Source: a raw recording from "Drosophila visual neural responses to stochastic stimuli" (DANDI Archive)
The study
The authors image neurons of the motion-detection circuit in the optic lobe of living flies viewing visual stimuli. They alter ion channel expression in single cell types and ask how the timing of inputs sets the speed tuning of motion detection. T4 (light edges) and T5 (dark edges) are direction-selective; Tm3 is one of the excitatory inputs to T4.

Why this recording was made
It is one of many, covering several manipulations and genetic controls, and was not chosen for what it shows. This female carries RNAi against the potassium channel slowpoke in Tm3; the imaged cells are T4 and T5, with GCaMP6f (brighter when calcium rises). Two-photon, 930 nm excitation. Left: fluorescence, fixed contrast. Right: dF/F against each pixel's 25th percentile in the clip, black -34.6% to white +303.2%. 195 frames, 0 to 59.69 s, each averaging 4 raw frames (about 0.31 s, at the stated 13 Hz; the header's 3 Hz is taken as an error), so faster changes are blurred. Only raw frames 1-780 of 12762 are shown. Smoothed by 1 px; apparently already motion-corrected, so black margins and jumps can occur; bleaching uncorrected. Stripes or uniform flicker are probably stray stimulus light. Stimulus identity and times are not stored; scale unknown; orientation may be rotated or mirrored.

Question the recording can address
Does T4/T5 calcium change during this minute, and if so where, when and how strongly?

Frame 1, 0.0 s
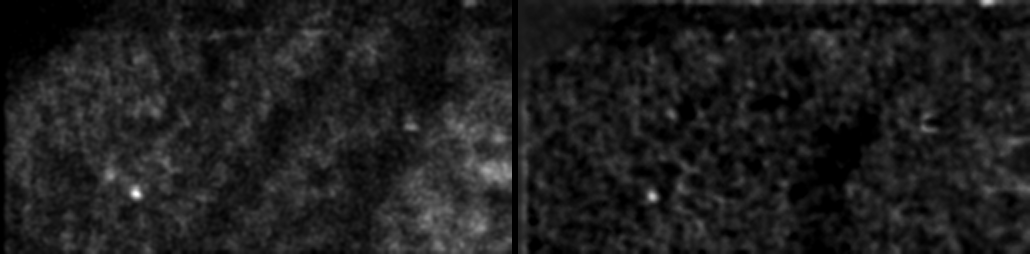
The T4 and T5 neurons compute local motion direction in the fly's optic lobe. T4 dendrites in the medulla collect light-edge signals and T5 dendrites in the lobula collect dark-edge signals; both send axons to the lobula plate, where four layers each represent one direction. Direction selectivity arises because inputs from neighbouring points in visual space reach each dendrite with different delays. Tm3 supplies T4 with fast excitation. Slowpoke is a calcium-activated potassium channel that helps membranes repolarise, so its knockdown in Tm3 could change the timing of that input and hence T4's preferred speed. Tm3 itself is not imaged; any effect would have to be read through T4 calcium, with T5 mixed in.

At this moment most of the labelled arbor appears near its resting calcium, with GCaMP6f fluorescence dim and grainy and dF/F close to baseline. Labelled neurites fill a broad region and a brighter one, separated by a weakly labelled band; these may be different neuropils or layers, but the frame cannot identify them. The brighter region need not be more active, since expression and density also set raw fluorescence. One compact spot in the broad region is raised in both views, possibly a single active terminal, though one frame cannot establish a transient.

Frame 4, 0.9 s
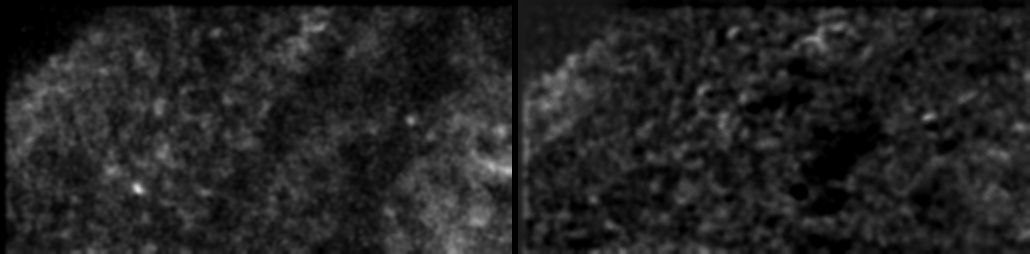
Two local groups of T4/T5 neurites appear to raise calcium within a second, while most of the arbor stays near baseline. GCaMP6f first brightens in a patch along the inner border of the broad region, beside the weakly labelled band, by 0.3 s; this patch remains patchily raised at 0.9 s. The outer margin of the same region follows, faint at 0.6 s and clearer at 0.9 s, in both fluorescence and dF/F, though modestly. Because T4/T5 arbors are retinotopic and their terminals are sorted by preferred direction, staggered local rises would fit depolarisation of different columns or layers opening voltage-gated calcium channels. The stimulus is unknown, so this order cannot be read as motion across the eye. Tissue displacement could contribute at the margin, but the brightening extends inward beyond a thin edge.

The compact spot noted earlier stays bright while its dF/F fades, so it is more likely a persistently bright structure, with slight movement affecting its dF/F, than a briefly active terminal.

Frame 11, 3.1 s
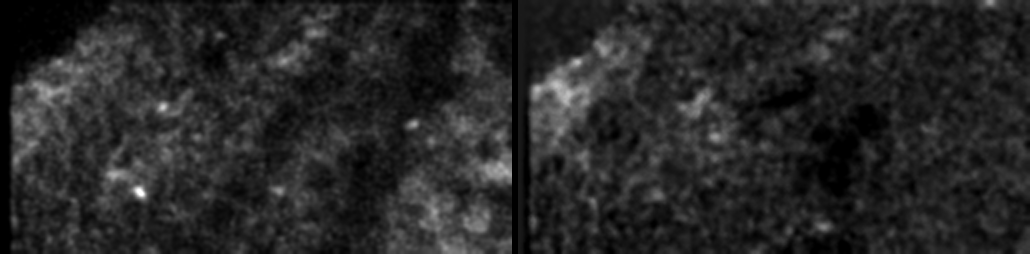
The T4/T5 neurites at the outer margin keep their calcium raised and then increase it further, making them the strongest responders so far. Their dF/F stays modest and uneven until about 2.5 s, then climbs at 2.8 and 3.1 s, with matching GCaMP6f brightening. GCaMP6f signals usually decay within several hundred milliseconds, so two seconds of elevation implies continued or repeated calcium entry, probably driven by ongoing synaptic input. The tissue also shifts slightly in the frame during this interval, which could exaggerate the brightest points on the edge, but the rise fills a band extending inward.

The patch beside the weakly labelled band does not follow this course: it fades by 2.5 s and returns only weakly. A small cluster deeper in the broad region stands out at 3.1 s but needs later frames to confirm it. The brighter region shows no sustained dF/F rise, so activity remains local. Without stimulus times or a control, none of this can be tied to slowpoke loss.

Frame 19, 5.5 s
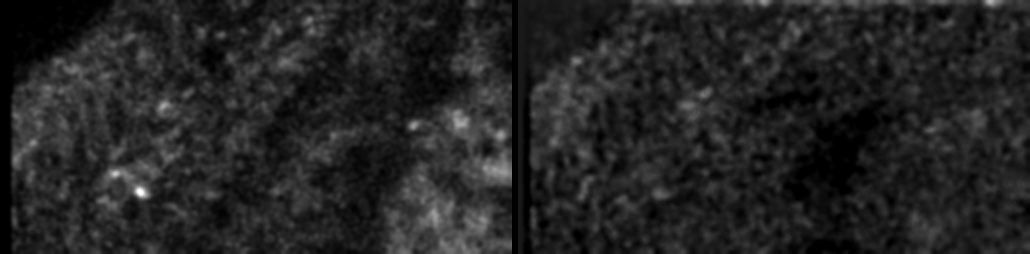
The margin T4/T5 neurites let much of their calcium go: it peaks near 140% above baseline at 3.1-3.4 s, is still high at 4.0 s, then falls to about 60% by 5.5 s, so the response has waned without quite ending. The cluster deeper in the broad region proves real, spreading into a branched patch by 4.0 s in both GCaMP6f fluorescence and dF/F, then fading to a weaker remnant. A thin process running inward from the margin also brightens around 3.4-4.0 s, suggesting that calcium rose along individual neurites.

The two groups fade over much the same period, which would fit a shared loss of synaptic drive, with pumps and exchangers then clearing calcium. Stray light in the tissue-free corner, probably from the stimulus display, stays level throughout, so no overall brightness change accompanied the fall. The fall takes over a second, longer than GCaMP6f decay alone usually needs, so calcium entry probably tapered off. Tissue movement blurs 4.3 s and may exaggerate the initial drop, but the later frames confirm the decline.

As these groups quieten, one compact patch in the brighter region rises to about 50% above baseline by 5.2-5.5 s in both views, probably a local calcium response beginning there.

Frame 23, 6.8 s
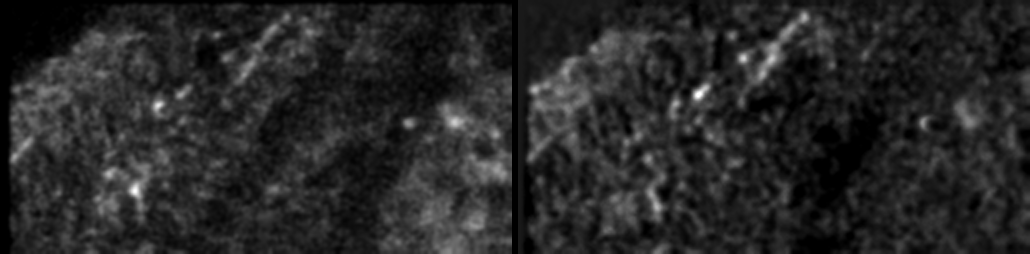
T4/T5 neurites in the broad region begin a second bout of activity after a partial lull, in which the margin never sank below about 55% above baseline. A thin, straight neurite close to the inner border, beside the weakly labelled band, starts to brighten at 6.5 s and stands out along its length by 6.8 s, in both GCaMP6f fluorescence and dF/F. Small spots in and near the earlier cluster rise with it, and the outer margin regains about 95%. Calcium entering along a depolarised neurite would fit this fast, elongated signal, and renewed synaptic drive could recruit several groups together. However, the tissue shifts at 6.5-6.8 s, leaving crescent-shaped dF/F at a steadily bright spot, and a change in depth could have brought the neurite into focus. Persistence in later frames would favour a calcium rise.

In the brighter region, the compact patch climbs to about 90-100% above baseline at 5.8-6.2 s, before the main shift, and stays high. Its neighbours stay near baseline, so a few neurites or cell bodies there have nearly doubled their fluorescence, a clear local response.

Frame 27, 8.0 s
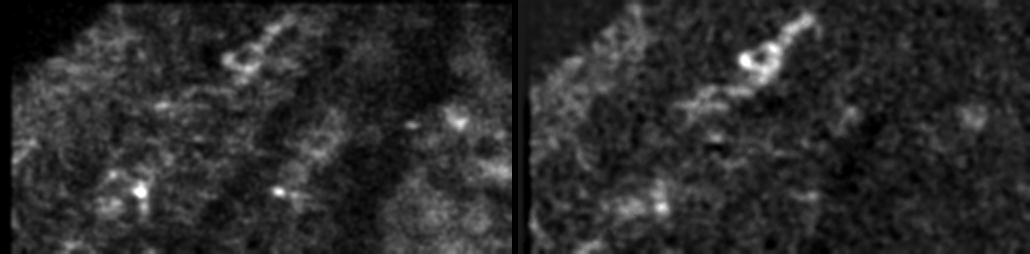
The neurite beside the weakly labelled band keeps its calcium high and becomes the strongest responder so far, which favours a real rise over a passing focus change. Its dF/F climbs from 6.8 to 7.4 s and holds to 8.0 s, with matching GCaMP6f brightening. It also proves less simple than the straight process described earlier: by 7.4 s it joins a bright spot through a loop around an unlabelled centre, and a fainter tail runs toward the earlier deep cluster, itself raised again. The loop could be branches passing around an unlabelled profile, or cytoplasm around a GCaMP-poor nucleus; the spot could be a varicosity. More than a second of elevation suggests continued calcium entry, probably synaptically driven, although a lasting depth shift could contribute.

A second cluster, well apart from the first and nearer the edge of the imaged field, becomes active around the persistently bright spot and roughly doubles its fluorescence by 7.4-8.0 s. The margin and the patch in the brighter region also stay raised, at about 80-100%. Branched neurites beside the weakly labelled band, which sat below their baseline, emerge in fluorescence but only just reach baseline dF/F; a steady spot among them brightens severalfold within two seconds, so they are probably entering the focal plane.

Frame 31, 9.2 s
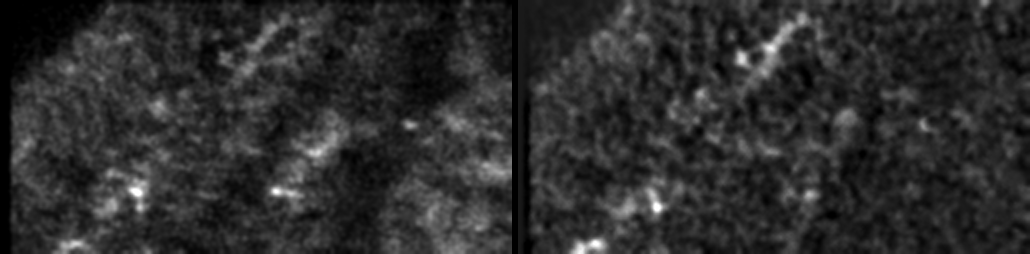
The T4/T5 neurites beside the weakly labelled band are returning toward baseline, but unevenly. The deeper tail fades first, mostly gone by 8.9 s, and the loop dims next, while its spot and the straight stretch still carry raised dF/F at 9.2 s. Fine branches clear calcium faster than thick ones because of their larger surface relative to volume, which could explain this order; so could several cells losing input at different times, or a small depth change, since the loop's outline also alters.

As this group declines, neurites beyond the second cluster, at the edge of the imaged field, climb from about 60% above baseline at 8.0 s to 130% by 8.6 s and hold there to 9.2 s. Matching GCaMP6f fluorescence over several frames supports calcium entry, though movement across the field's edge may contribute. The second cluster itself stays active at about 100%, whereas the outer margin and the compact patch in the brighter region fade.

Activity is therefore changing location rather than ending everywhere. Different columns or layers may be receiving drive, but the branched neurites beside the band keep gaining fluorescence, steady spot included, so the focal plane is probably still changing and could reveal some neurites while hiding others.

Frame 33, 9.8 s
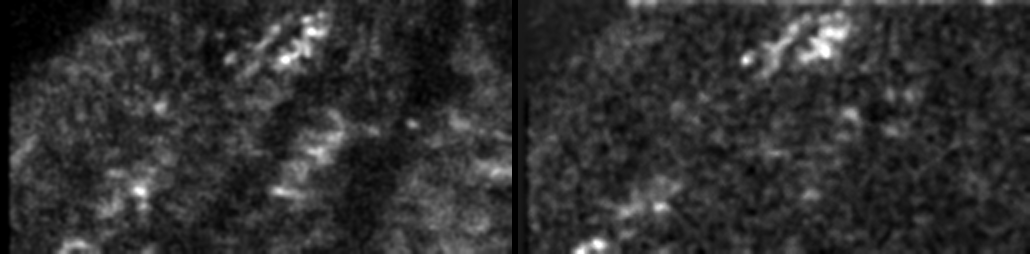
T4/T5 neurites lying alongside the straight neurite raise calcium sharply and become one of the strongest responders so far. They occupy the place, and repeat the outline, of the patch that brightened beside the weakly labelled band in the first seconds, so the same arbors are probably active again, now far more strongly. Their GCaMP6f fluorescence and dF/F are low at 9.2 s, diffusely raised at 9.5 s, and by 9.8 s concentrated in several bright swellings. These may be varicosities or terminals, where voltage-gated calcium channels would give large local signals. The straight neurite and its spot stay raised, so the return to baseline described at 9.2 s was incomplete. Neighbouring cells probably receive drive in succession, although connected branches of the same cells could also be recruited late.

The tissue shifts slightly over these frames, and a depth change may have sharpened the swellings, but most other structures do not brighten with them, which favours calcium entry. The second cluster stays near its earlier level while the neurites beyond it, at the field's edge, remain active. The brighter region stays near baseline.

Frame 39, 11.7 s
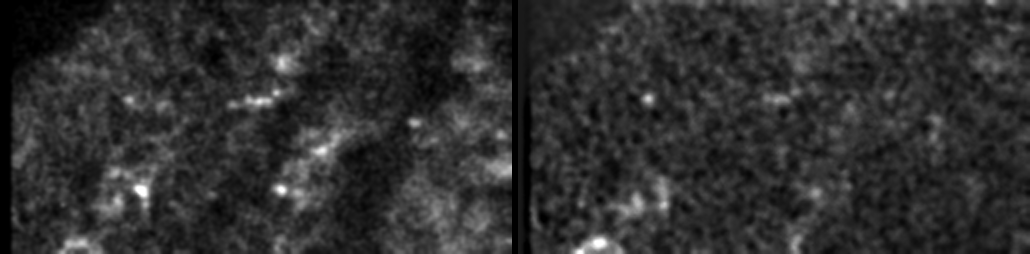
The swollen T4/T5 neurites reach peak calcium at 10.2 s and then recover, returning almost to baseline by 11.7 s. The neighbouring straight neurite and its spot are already fading at 10.2 s, so activity passes from one group to the other with some overlap. That sequence would fit separate cells or branches losing and gaining drive at different times. Stray light, probably from the stimulus display, climbs over the same seconds; in other flies of this dataset with the same light course, control included, T4/T5 calcium bursts of one to two seconds begin around then, so this is the best candidate so far for a visual response. The swellings decline over more than a second, as if calcium entry tapered while pumps and exchangers cleared it; a depth change may exaggerate the last drop, between 11.4 and 11.7 s.

Recovery is not general: neurites at the field's edge stay strongly active, and the second cluster remains raised at about 100%. A small spot near the earlier deep cluster emerges and more than doubles its fluorescence by 11.7 s. A thin neurite near the recovering group becomes distinct from 10.8 s and reaches about 80% above baseline by 11.7 s. It could be entering focus or beginning a response. The brighter region shows no strong response.

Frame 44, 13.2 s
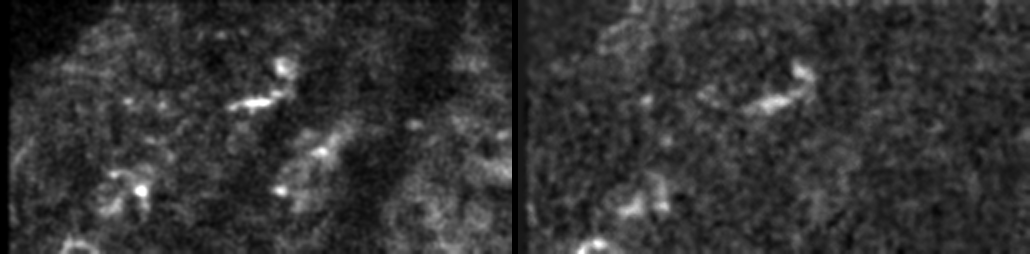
The thin T4/T5 neurite that became distinct from 10.8 s keeps raising its calcium, which favours a response over a focus change alone. The rise is gradual: its straight stretch goes from about 80% above baseline at 11.7 s to 150% at 13.2 s, the bulb beyond its end follows unevenly, and by 13.2 s the two form a continuous hook, with matching GCaMP6f brightening. This slow build-up suggests sustained or repeated synaptic drive rather than one brief calcium influx, though neurites sliding into the focal plane would also brighten slowly. The stretch and bulb probably belong to one branch, but overlapping neurites from different cells could look the same.

The second cluster stays active at about 100%, and the small spot near the earlier deep cluster also stays raised. The neurites at the field's edge hold a strong signal. A stretch of the outer margin that was only weakly active in the opening seconds shows a patchy rise at 13.2 s and needs later frames to confirm it. The brighter region remains near baseline.

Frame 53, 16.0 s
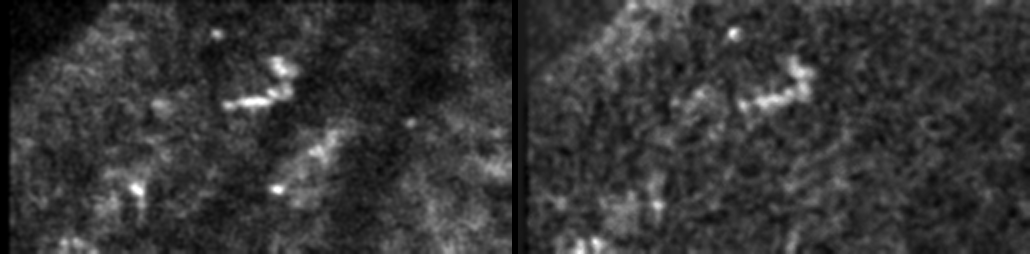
The hook-shaped T4/T5 neurite holds its calcium high for nearly three more seconds, with the peak moving within it. The straight stretch is strongest at about 14.2-14.8 s, near 190% above baseline, then eases by 16.0 s to resemble the bulb, leaving a beaded signal along the whole hook. GCaMP6f decay alone would not sustain this, so calcium entry probably continues, perhaps at several varicosities, though small focus shifts could alter the beads.

Other neurites join locally. The patchy rise at the outer margin proves real, spreading inward as a diffuse band of raised dF/F by 16.0 s; tissue displacement may sharpen its edge. Between the margin and the hook, a compact spot appears by 14.2 s and strengthens to 16.0 s in both GCaMP6f fluorescence and dF/F, possibly a single varicosity or a neurite cut in cross-section. The first deep cluster, active at 3-5 s, also regains a small branched signal of about 70-80%, with the small spot beside it strongly raised until about 15.7 s.

The second cluster weakens slightly, and the neurites at the field's edge stay raised but below their earlier level. The brighter region remains near baseline. Stray light, probably from the display, is now high across the field, so faint diffuse dF/F is slightly inflated.

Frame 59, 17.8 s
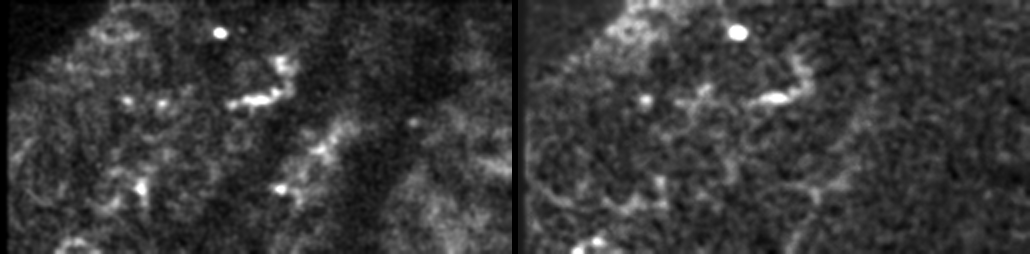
The T4/T5 neurite seen as a compact spot between the margin and the hook becomes the strongest responder so far. Its calcium climbs from 16.0 to 16.9 s and stays high through 17.8 s, averaging about 390% above baseline; its centre reaches the display limit in both views, so the true peak is higher. A confined signal this steep would fit a varicosity where voltage-gated calcium channels are concentrated, or a neurite crossing the plane.

The small spot beside the first deep cluster, which had dropped at 16.0 s, recovers from 16.6 s and strengthens by 17.8 s, in both GCaMP6f fluorescence and dF/F; its abrupt dip suggests a brief focus change. The cluster itself, now a small branched patch, exceeds 100%, its strongest so far. The outer margin also intensifies from 16.3 s and stays near 140-160%. In the hook, the bulb fades while the straight stretch recovers by 17.8 s, so drive or clearance probably differs along it.

Thin, curved outlines appear in both regions at 17.8 s, including around unlabelled profiles. Their simultaneous arrival in scattered places suggests a small depth shift more than a general calcium rise, and the brighter region still shows no strong response.

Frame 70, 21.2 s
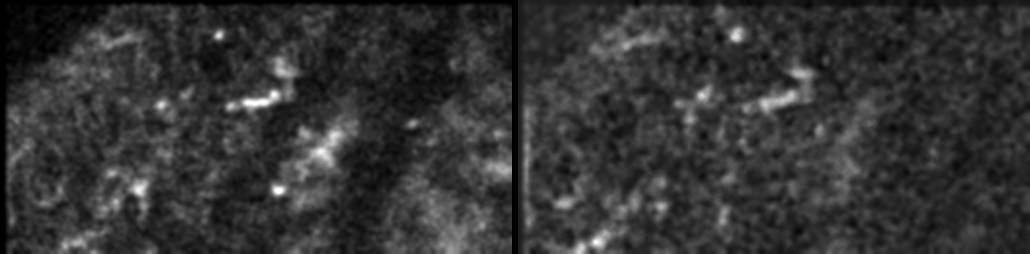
The T4/T5 neurite at the compact spot holds strong calcium for about three more seconds: its dF/F stays at the display limit through 20.6 s, then drops sharply by 21.2 s. GCaMP6f decay alone would not sustain that plateau, so calcium entry probably continued until shortly before the fall. A thin process leading into the spot is faintly visible around 18.5-20.0 s, favouring a varicosity or a bend in a neurite. However, the smaller second spot, which faded and returned with small tissue shifts, also disappears by 21.2 s, so a depth change may exaggerate both losses.

The outer margin recovers more gradually, from a diffuse band at 18.5-19.1 s to one thin process, as if most neurites there lost drive. The branched patch and hook stay raised, the hook more weakly, arguing against general recovery. Branched neurites beyond the hook show a faint, diffuse dF/F rise, but movement in depth could account for it.

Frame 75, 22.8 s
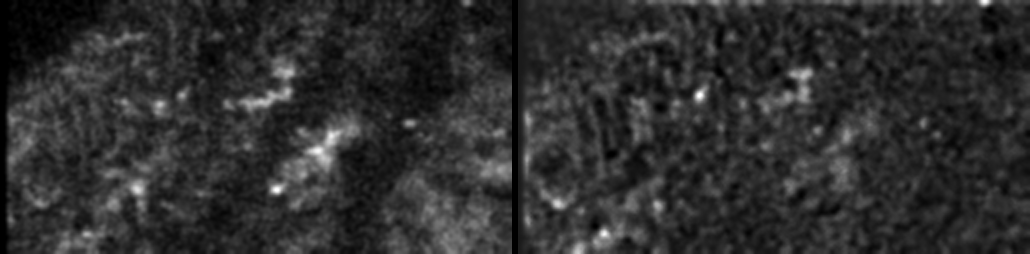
Most of the responding T4/T5 neurites are now losing calcium, with no strong new group replacing them. The compact spot keeps fading and is essentially gone by 22.2 s in both GCaMP6f fluorescence and dF/F. Because the hook stays in view meanwhile, calcium clearance after input ends is plausible, though a local focus change remains possible. The hook declines more slowly: its straight stretch dims and breaks into beads while the bulb keeps more of its dF/F, reversing their order at 17.8 s. That would fit drive or clearance differing along the neurite. The margin process also weakens, and the branched patch shrinks to one small spot that is still raised at 22.8 s.

Branched neurites beyond the hook gain some fluorescence, but their dF/F stays faint and breaks into streaks at 22.5 s. Tissue movement, which also ripples the tissue near the margin at 22.8 s, probably explains much of this. The ring around an unlabelled profile is similarly ambiguous. The field-edge neurites remain patchily raised, and the brighter region stays near baseline.

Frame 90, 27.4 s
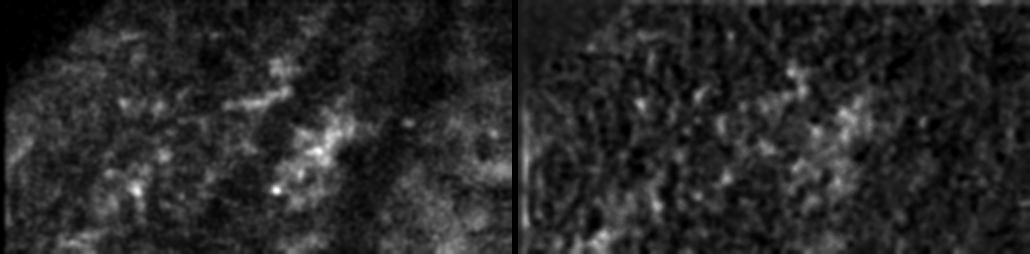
The T4/T5 neurites beyond the hook begin a weak but broad rise, becoming the widest responding group by 27.4 s. Their dF/F ebbs to about 33% above baseline at 24.3 s, then builds patchily from 25.2 s to about 70%, and GCaMP6f brightens across the branches by 27.4 s. The diffuse signal they carried near 20 s was of similar size, so this looks like a second rise of the same arbors. A gradual rise over many branches would fit modest synaptic drive reaching several overlapping arbors; the grainier, shifted final frame may still exaggerate it.

The hook keeps moderate calcium throughout. Its straight stretch regains a continuous signal at 23.4 s and weakens clearly only by 27.4 s, so the decline and beading noted at 22.8 s were probably partly a focus change.

The compact spot between the margin and the hook, strong until 20.6 s, comes back from 23.7 s at about 80%, peaks near 160% at 25.2 s and is nearly gone by 26.2 s, either a renewed calcium influx or the neurite crossing focus. The small spot beside the first deep cluster also returns, above 100% from 24.9 s. The field-edge neurites stay raised, the margin process fades, and the brighter region remains near baseline.

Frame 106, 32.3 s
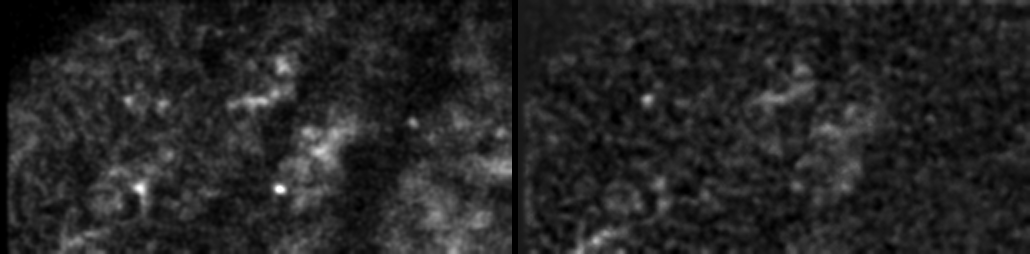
The branched T4/T5 neurites beyond the hook sustain their calcium rise and then partly recover. Steadier frames from 28.3 s confirm the response despite the shifted frame at 27.4 s. It concentrates in a branch point near the weakly labelled band, strongest at 28.9-29.8 s in both GCaMP6f fluorescence and dF/F, then falls by 30.8 s to a diffuse, modest signal that persists to 32.3 s. Strong drive to a few branches over weaker drive to the wider arbor would fit this. A thin process reaching into the band is faintly raised around 29.8 s, possibly a neurite of the same cells.

The hook's straight stretch regains a continuous signal by 31.4-32.3 s, so its weakening at 27.4 s was not a lasting recovery. The field-edge neurites remain strongly active until about 31 s, then ease. The small spot beside the first deep cluster stays raised throughout, with a brief dip around 29.8 s, and stands out again from 30.8 s; the compact spot nearer the margin stays at baseline. A ring near the second cluster at 32.3 s may reflect a depth change. The brighter region stays near baseline.

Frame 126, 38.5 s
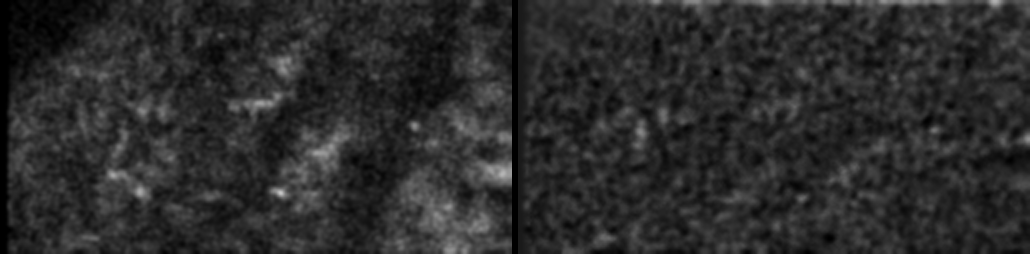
The T4/T5 neurites enter their quietest period since the opening seconds, as the remaining active groups lose calcium one after another. The small spot beside the first deep cluster drops out by 33.8-34.2 s, and the branched neurites beyond the hook fade to near baseline by about 36 s. The field-edge neurites flare again at 33.2 s, so their earlier easing was only a pause; they then decline over about four seconds. The hook fades slowly too, leaving only a faint trace of its straight stretch at 37.5 s.

The hook and branches stay visible in GCaMP6f fluorescence while their dF/F falls, so calcium clearance explains this better than loss of focus. Such a broad decline would fit a shared drop in synaptic drive. A stimulus pause is unlikely to be the reason: stray light, probably from the display, climbs again from about 33 s, and over the same seconds other flies of the dataset show brisk T4/T5 bursts. Adaptation, a stimulus outside these cells' receptive fields, slow depth drift or some bleaching could contribute.

At 38.5 s the tissue shifts, so the weak dF/F streaks along the weakly labelled band and a small patch toward the outer margin cannot yet be called responses. The brighter region remains near baseline.

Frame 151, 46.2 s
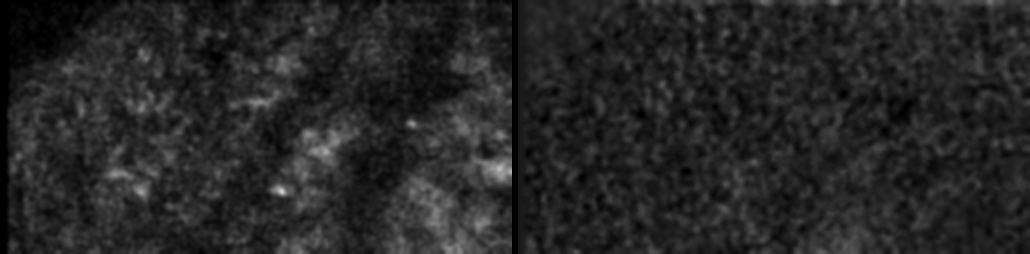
The T4/T5 population stays near resting calcium for almost eight seconds, its longest quiet period so far. The dF/F streaks along the weakly labelled band and the patch toward the outer margin are gone by 39.7 s, so they were probably displacement or very brief signals. The hook keeps only a trace of dF/F at 39.7 s, and the branched neurites beyond it show no sustained rise. Both remain visible in GCaMP6f fluorescence, so low synaptic drive explains the quiet better than lost focus or bleaching. The display has probably not gone dark: stray light is as high here as during 14-20 s, when several groups were active, and begins to fall only near the end. Much of the earlier activity was therefore not a simple response to overall brightness.

One compact spot between the margin and the hook brightens in both views from 43.1 s, peaks near 80% at 43.7 s, weakens over the next two seconds and is gone by about 46.5 s. It could be a small calcium influx in one varicosity, though a neurite crossing focus would look similar. The field-edge neurites flicker weakly around 43.7 s. A very faint haze beside the brighter region at 46.2 s is too weak to call a response.

